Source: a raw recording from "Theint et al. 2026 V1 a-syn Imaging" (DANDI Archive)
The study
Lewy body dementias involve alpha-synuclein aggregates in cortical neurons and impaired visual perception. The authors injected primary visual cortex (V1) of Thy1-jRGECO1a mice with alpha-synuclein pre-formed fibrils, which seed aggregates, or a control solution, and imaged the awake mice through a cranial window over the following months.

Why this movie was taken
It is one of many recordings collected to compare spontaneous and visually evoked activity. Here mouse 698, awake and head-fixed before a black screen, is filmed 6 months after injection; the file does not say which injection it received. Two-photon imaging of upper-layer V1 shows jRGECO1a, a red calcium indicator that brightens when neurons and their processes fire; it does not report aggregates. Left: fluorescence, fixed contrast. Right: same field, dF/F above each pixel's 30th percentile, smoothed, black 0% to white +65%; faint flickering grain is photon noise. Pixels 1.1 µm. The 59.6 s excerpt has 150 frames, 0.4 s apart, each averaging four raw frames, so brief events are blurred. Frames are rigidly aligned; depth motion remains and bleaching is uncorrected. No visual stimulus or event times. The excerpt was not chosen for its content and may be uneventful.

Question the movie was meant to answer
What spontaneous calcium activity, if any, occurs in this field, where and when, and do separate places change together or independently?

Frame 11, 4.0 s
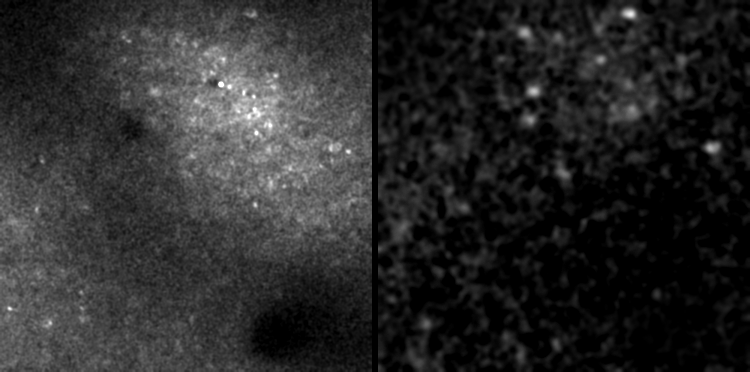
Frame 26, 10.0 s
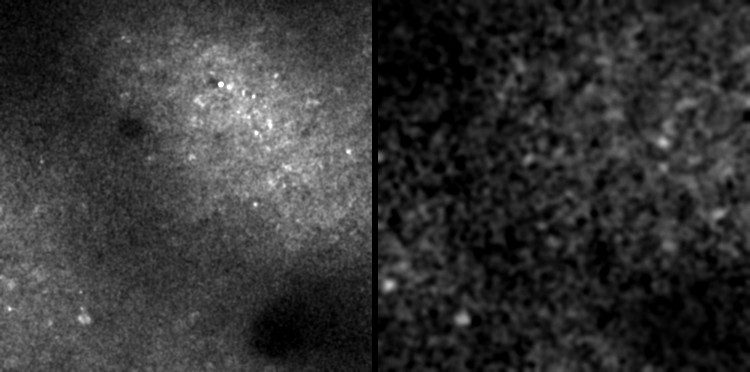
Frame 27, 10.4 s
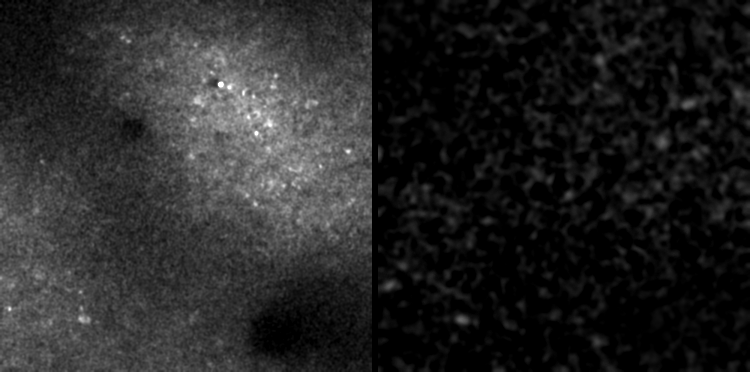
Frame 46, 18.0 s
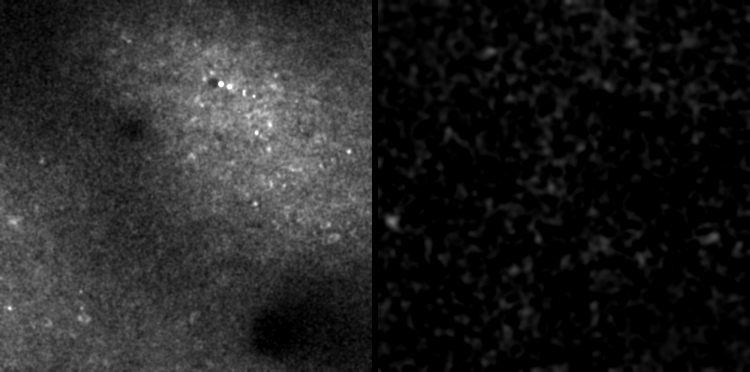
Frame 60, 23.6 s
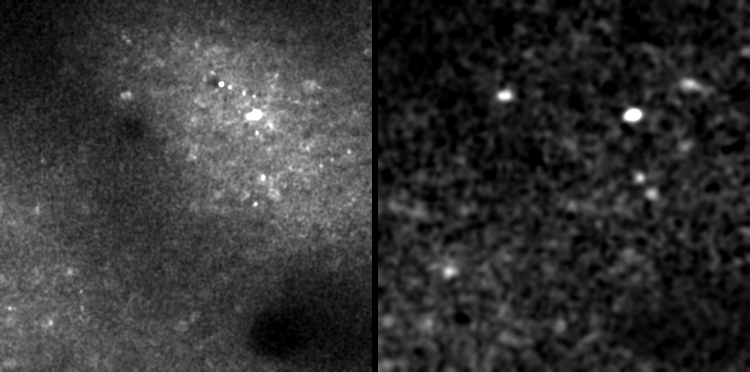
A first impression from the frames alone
A stable core of cells reassembles through the minute while its far-side partners change. Seen: the puncta-cluster neuron and the same deeper cell are lit together at 3.2, 23.6, 34.0-34.4, 49.2, 52.4 and about 57.6 s, and the small-void ring joins most of these. The far-side site differs: at 3.2, 23.6 and 34.0 s the brightest site across the lane sits in a different place. This refines the notes, which speak of one far-side soma. Knowledge: spontaneous ensembles occur in visual cortex. Inference: a fixed core with rotating distant members would fit local recurrent coupling plus variable long-range recruitment better than one fixed, field-wide group. A repeated depth excursion exposing the same plane could imitate it.

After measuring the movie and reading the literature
Four neurons often fire together; rotating partners unproven
In an awake mouse facing a black screen, four visual-cortex neurons light up together far more often than chance, but all four joined only 4 of 10 episodes, and a distant cell joined as often as one of the supposed core cells, so a fixed core with rotating distant partners is not supported.

First, what cannot be tested here: cause, since there is no pupil, running, perturbation or full-rate recording; true depth motion, from one plane; and persistence of this group, because none of five other movies shares the field. The source paper could not be opened.

The coincidence is real. The bright cell among static puncta, the ring beside the void 142 µm away, a third soma and a fourth the reader missed have pairwise correlations of 0.53-0.77, unmatched in 140 circular shifts. Given no hint, a clique search returns exactly these four, overall and in both halves, even after regression on motion, focus and brightness proxies. Removing the reader's frames weakens but keeps it (0.47-0.58). Five other busy cells do not follow. Dark-centred rings show that the three named sites are cell bodies.

The core is less stable than claimed. In the cluster cell's 10 episodes the ring joins 8, the fourth cell 7 and the third cell 6; the three named cells join together in 5, all four in 4. The cluster cell also fires without them (frames 99-100).

The rotating far side is not supported. The brightest far site does differ at frames 9, 60 and 86, but (48,322) is active in all three episodes and in 6 of 10, exactly as often as the third 'core' cell. The frame-9 sites show no relation to the core. Far-side patterns are no more variable than near-side ones. Against my own reading, (48,322) is a modest partner: p 0.007 uncorrected by cluster episodes, 0.264 by ring episodes, and r 0.02 once the listed frames are dropped. One far site, (71,270), does look like an occasional partner (3 of 10).

Could the processing make this? Four-frame averaging to 0.4 s hides order and makes near-coincident firing look simultaneous; it cannot by itself align particular cells repeatedly. Display clipping affects the brightest cell, but both panels agree. Rigid alignment leaves at most 0.4 px. Regressors absorb 41-56% of core variance, so some shared non-neuronal contribution remains possible. The excerpt is one minute.

Groups of 3-4 co-active sites exceed shifts in 5 of 5 other movies after regression, but persist as a trio in both halves in only 4 of 5. The nearest paper read, PMC8376248, already describes V1 ensembles with stable and changing members. What remains is one ordinary instance with probabilistic membership. Local coupling is inference, and the unknown injection rules out any statement on alpha-synuclein.

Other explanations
1. Fixed local core with rotating long-range members (first reader). For: (71,270) joins only 3/10 cluster episodes (p 0.079), though 3/7 ring episodes (p 0.007); the brightest far site changes in single frames. Against: the core is complete in 4-5/10; (48,322) joins 6/10 (p 0.007), equal to the deeper cell; (22,265) and (13,221) are unrelated to the core (r 0.11, -0.08 with the cluster; p 0.93, 0.81 for joining), so chance explains them; far-side episode similarity (0.091) is not lower than near-side (0.080). Caveats: the p for (48,322) is uncorrected over about 9 far sites tried, is 0.264 for ring episodes (4/7), and its cluster r falls to 0.02 with listed frames removed. About 10%.
2. Depth or lateral motion. Against: residual shifts at most 0.4 px; correlations survive a focus proxy; cells dissociate; far sites lie about 50-60 px apart, so not one displaced cell. For: frames 9 and 124 have somewhat low template similarity (z -1.4, -1.8). True depth cannot be measured from one plane. About 6%.
3. Neuropil or global brightness. Local subtraction and global regression leave r 0.49-0.76 among the four. About 3%.
4. Branches of one deep neuron. Against: soma-like rings and dissociations. About 3%.
5. Arousal or movement driving a subset: untested, no behavioural record; about 35% as the cause, compatible with the ensemble reading.

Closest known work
PMC8376248 (opened, passages read): awake mouse V1 layer 2/3, spontaneous and evoked activity. Same: ensembles beyond shuffled data, with stable 'core' neurons (about 68%) and lost or new members. Differs: GCaMP, 5-min sessions compared over days to weeks, not episodes within a minute. Left as new: only this instance.
PMC8643497 (opened, passages read): fibril-seeded mice, S1; pairwise correlations unchanged at rest, raised during whisking. Same: correlations against circular shifts in an alpha-synuclein model. Differs: area, indicator, no named ensembles.
PMC6974354 (not opened, abstract only): correlated layer 5 tuft signals in V1; source of the single-neuron rival.

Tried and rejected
Deeper cell as (261,178) or (271,150): uncorrelated with the cluster (r -0.07, 0.03). First automated ROI list missed (273,193) and returned another clique; a list limited to ROIs with at least 4 events found the core. Left-panel peaks missed the saturated cluster cell. Fall of correlation with distance: fraction of pairs above 0.4 only 0.027 to 0.014, mean r near zero. My first draft counted 9 episodes from the core's own mean, which is circular; replaced by the cluster cell's 10 (or the ring's 7) episodes. Also withdrawn: that every other movie holds a comparable group stable in both halves; one does not. A further far-side candidate, (38,182), joins 3/10, p 0.41.

